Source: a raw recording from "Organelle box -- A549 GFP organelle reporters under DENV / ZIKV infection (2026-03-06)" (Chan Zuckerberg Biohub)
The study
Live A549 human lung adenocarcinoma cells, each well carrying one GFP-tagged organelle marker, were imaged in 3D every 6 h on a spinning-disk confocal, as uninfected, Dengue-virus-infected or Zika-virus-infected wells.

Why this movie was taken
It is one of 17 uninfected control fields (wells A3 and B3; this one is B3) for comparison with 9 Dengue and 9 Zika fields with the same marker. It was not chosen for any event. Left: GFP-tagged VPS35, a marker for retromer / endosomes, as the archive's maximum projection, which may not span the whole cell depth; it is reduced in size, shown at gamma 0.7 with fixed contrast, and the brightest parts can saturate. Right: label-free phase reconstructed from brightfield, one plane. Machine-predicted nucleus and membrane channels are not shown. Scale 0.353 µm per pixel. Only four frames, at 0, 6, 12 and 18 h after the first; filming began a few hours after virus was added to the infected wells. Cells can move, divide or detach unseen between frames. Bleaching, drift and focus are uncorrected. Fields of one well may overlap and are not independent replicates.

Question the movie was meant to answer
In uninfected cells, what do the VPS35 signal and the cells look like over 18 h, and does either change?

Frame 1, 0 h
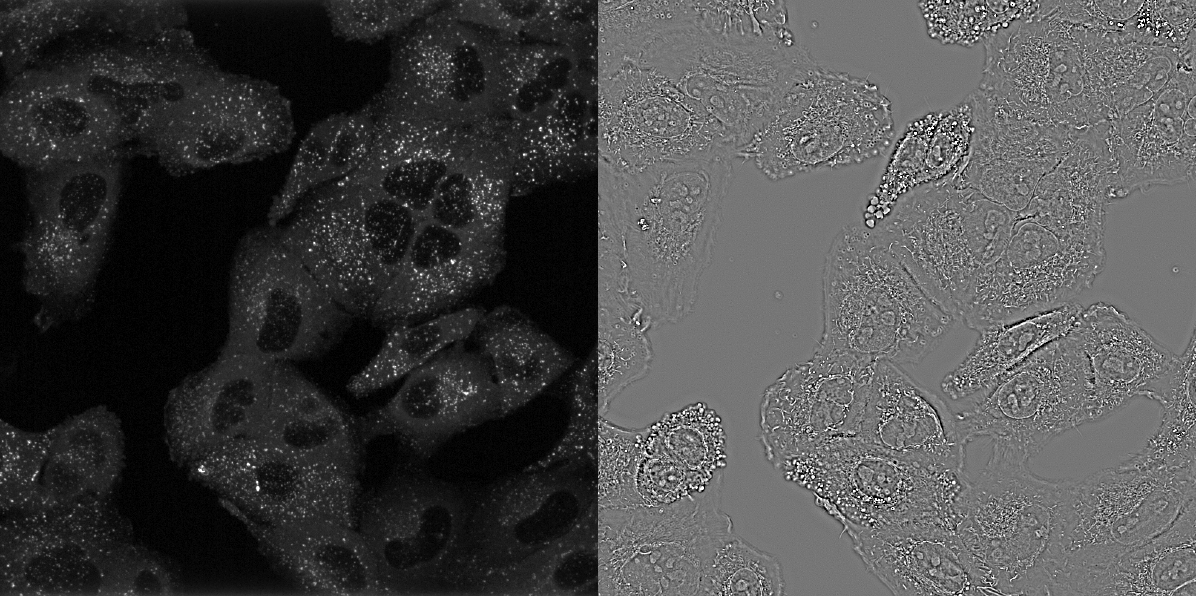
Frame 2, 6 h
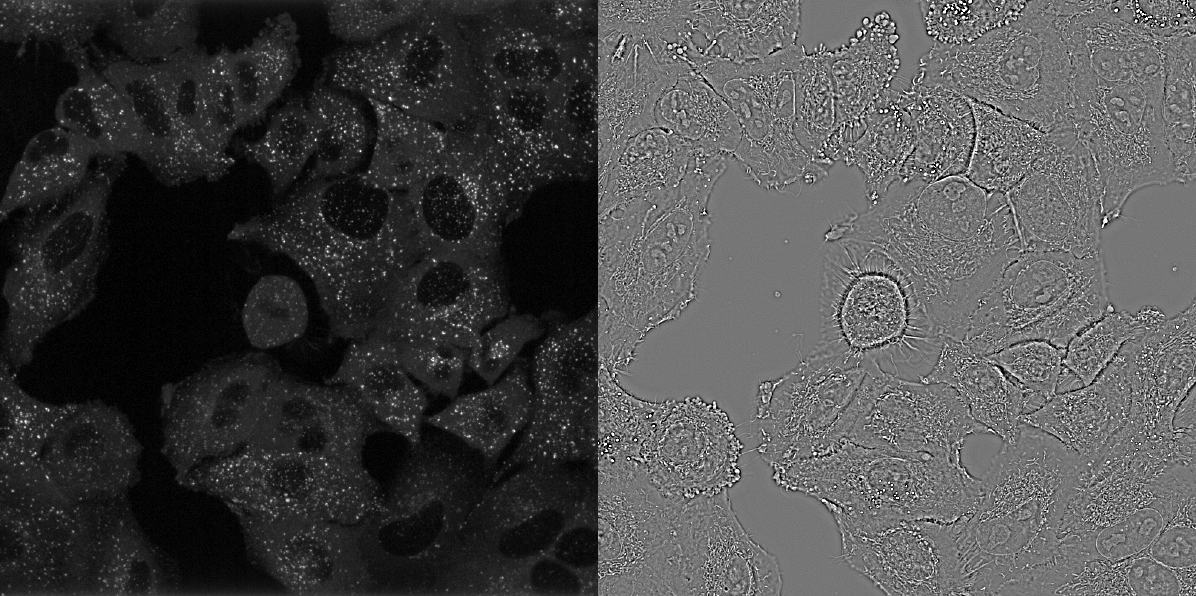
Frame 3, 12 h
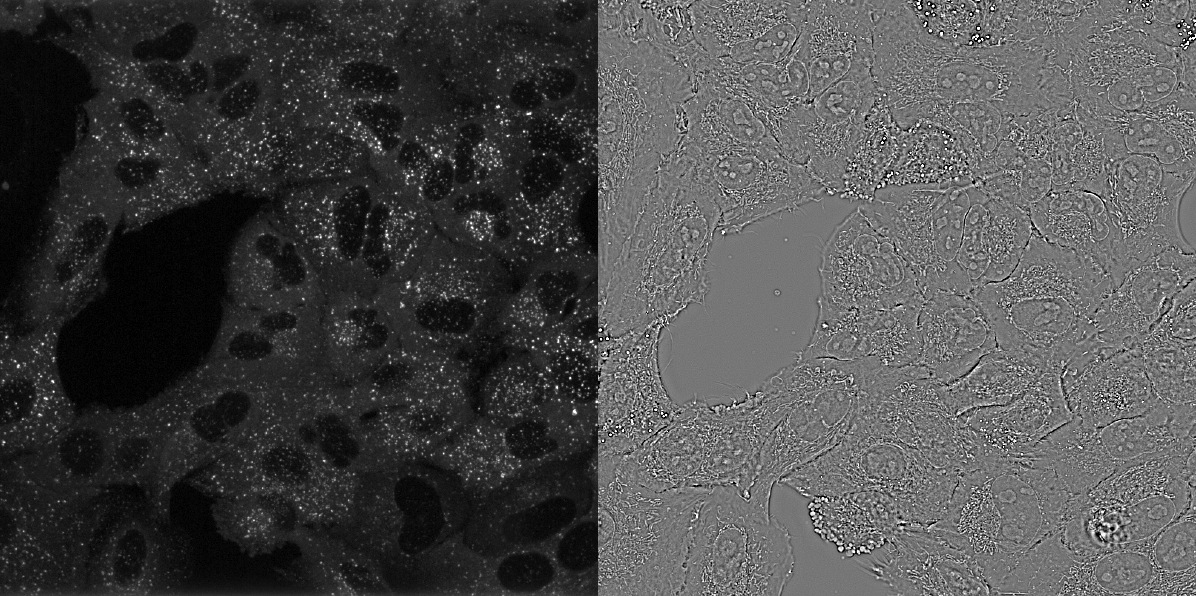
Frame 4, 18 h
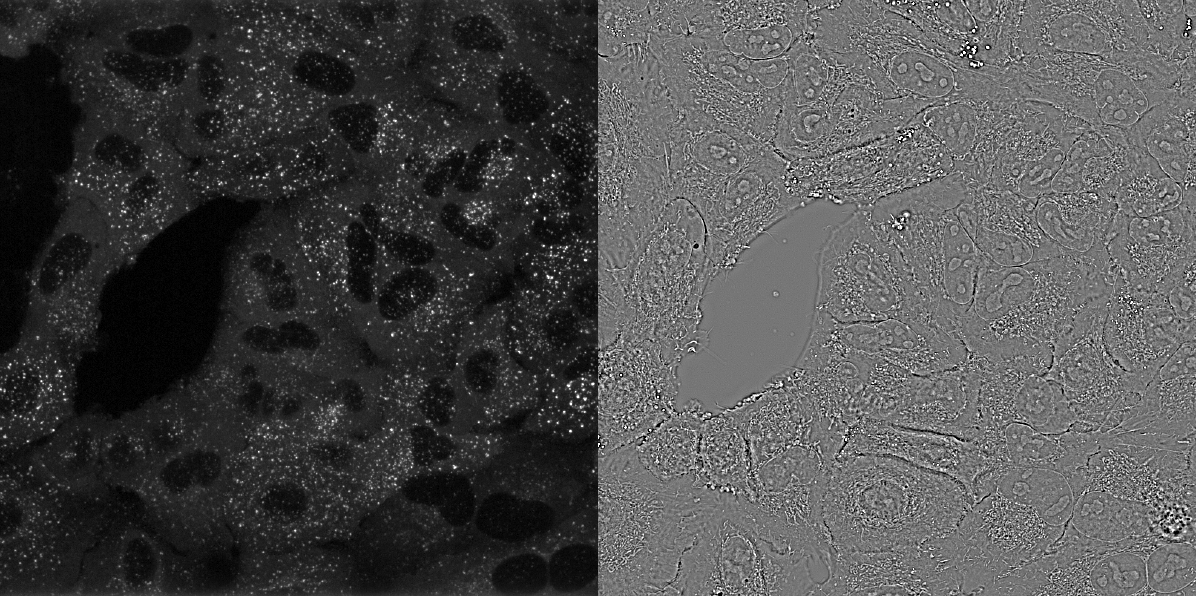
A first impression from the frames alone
Both putative daughters of the one visible mitosis have lobed or split nuclei that persist for at least 6 h. At 12 h two cells lie one above the other, on either side of the position the rounded cell held at 6 h. The upper has a nucleus of several lobes and the lower has two unequal nuclear profiles. At 18 h two cells in the same places still have a multilobed nucleus and a bilobed or touching pair, whereas many neighbours have smooth oval nuclei. If they are sisters, the matching defects suggest a shared mitotic fault, such as scattered or lagging chromosomes or a multipolar spindle, or envelopes that re-formed around a centrosomal hollow. Persistence argues against a brief early-G1 shape. Earlier notes treated the lobing mainly as endosomes indenting nuclei; a division origin is a separate explanation. Lineage is inferred across a 6 h gap.

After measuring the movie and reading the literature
Two likely sister cells have lobed nuclei
In one uninfected lung-cancer field, a dividing cell is followed by two neighbouring cells with lobed or split nuclei, but pairs of neighbours this uneven also occur elsewhere in these fields (6 of 53 measured), so a shared division fault is not shown.

What cannot be tested comes first: there is no DNA or envelope label, no stack and no filmed anaphase, and lineage crosses a 6 h gap. The cause of the lobing is therefore open.

The description itself holds for one putative pair. At 6 h a rounded cell has a single dark bar about 12 by 4-5 µm, like a metaphase plate edge-on. At 12 h the cell above has a dumbbell-shaped nucleus and the cell below two unequal profiles. At 18 h the upper nucleus is still multilobed (solidity 0.79 at both times), while the lower is one mildly bilobed body (0.89). Clear persistence is thus one of two.

Sisterhood is likely but inferred. At 12 h the cells lie within about 8° of the plate's normal, centred about 4 µm from it, with nuclear areas of 172 and 178 µm²; at 18 h the line has turned about 30° away and the areas are 169 and 215. A single straight bar disfavours a multipolar spindle. Lagging chromosomes remain possible.

Uneven nuclei are common. Of 100 vetted masks in four control fields, 32 are at or below 0.895 and 8 at or below 0.80. Among 53 close neighbour pairs, 6 are both uneven and 4 meet the stricter pairing. One neighbour is bilobed in all four frames with no division seen. So matching does not demand a shared fault.

Three results go against calling it merely ordinary. Joining the lower cell's 12 h profiles gives 0.75, so both sisters are then extreme, although the base rate did not join split nuclei. Daughters of seen divisions are uneven in 4 of 6: both here, and one of two in each of two Zika-field divisions. And the upper nucleus lies in the worst tenth. A general division origin of lobing therefore stays plausible, on very few events.

The centrosomal-hollow idea has mixed support: the 12 h hollows hold brighter VPS35 signal (1.25 and 1.23), but the 18 h upper hollow does not (0.80), and only 18 of 32 other uneven masks do.

Maximum projection could turn one U-shaped nucleus into two profiles, or overlay two nuclei; phase outlines at the same places make this unlikely for the upper cell, less so for the lower at 12 h.

The nearest paper opened shows daughters of apparently normal divisions keeping misshapen nuclei under TPX2 overexpression; YB-1 loss also gives lobed nuclei without multipolar spindles. The record reports nothing. What remains is one unperturbed pair: a real observation, with its proposed fault unproven.

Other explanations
1. Chromosome segregation fault (lagging or scattered chromosomes) in both sisters: about 22%. For: split profile in the lower cell at 12 h; 2 of 2 daughters uneven. Against: one compact bar, equal 12 h areas, profiles one body by 18 h. Test needed: DNA-labelled anaphase; cannot be run.
2. Multipolar spindle: about 4%. Against: single straight bar and two cells across it. A third lobed cell (369, 328; 120 µm², 0.77) lies nearby and its origin is untracked.
3. Envelope re-formed around the centrosomal organelles in an otherwise normal division: about 15%. For: bright hollows in 2 of 2 nuclei at 12 h. Against: 18 h upper hollow dark; 18 of 32 elsewhere. Test needed: centrosome and lamin markers; cannot be run.
4. Wrong lineage (one or both cells migrated in): about 20%. For: 6 h gap, crowded field, 18 h axis off by 30°. Against: 12 h axis, midpoint and areas.
5. Overlapping nuclei or projection effect: about 8%. The lower 12 h pair may be a U-shaped nucleus with its bridge out of plane.
6. Endosome spots creating false lobes: about 5%; the lobes survive 3-7 px median filters.
These overlap and do not sum to 100%.

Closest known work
Nearest: PMC7072206 (opened at passages), TPX2 overexpression in RPE-1. SAME: apparently normal divisions give daughters with misshapen nuclei, centrosome and Golgi in the hole, still present in interphase, with no rise in segregation errors. DIFFERS: induced overexpression, doughnut nuclei, DNA and lamin imaged.
PMC4350100 (opened at passages), YB-1 knockdown in HeLa. SAME: lobed nuclei attributed to disturbed envelope reassembly, no multipolar spindles. DIFFERS: knockdown.
PMC5870926 (opened at passages), KPNA7 depletion. SAME: lobed nuclei in cancer cells; 17% abnormal nuclei already in Hs700T controls. DIFFERS: no sister tracking.
PMC7290758 (opened at passages): compact Golgi at the centrosome in G1 RPE1. DIFFERS: nuclear lobing is not its subject in the passages read.
PMC2851613 (abstract only): micronuclei after lagging chromatids or bridges persist up to one cycle in hydroxyurea-treated HeLa. DIFFERS: drug, micronuclei.
LEFT AS NEW: only one unperturbed A549 pair with inferred lineage, which adds no mechanism.

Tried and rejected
- Fully automatic segmentation: it also caught cell-edge gaps, missed dim-cell nuclei and merged neighbours. Hand-vetted masks were used instead; neither blinded nor independent.
- Division controls: Zika telophase at 6 h gives, at 18 h, solidity 0.73-0.81 and 0.93-0.94; Zika mitosis at 12 h gives, at 18 h, 0.94-0.95 and 0.79-0.86. A round pair in uninfected1_5 could not be followed.
- Hollow test: positive at 12 h, not at 18 h in the upper cell, and weak in the population, so the mechanism is not claimed.
- Area as ploidy: probable mother 233 µm² at 0 h, daughters 350 µm² in total at 12 h; flat area is not DNA content.
- Repeated or saturated frames: frames differ; about 0.2% of pixels saturated.

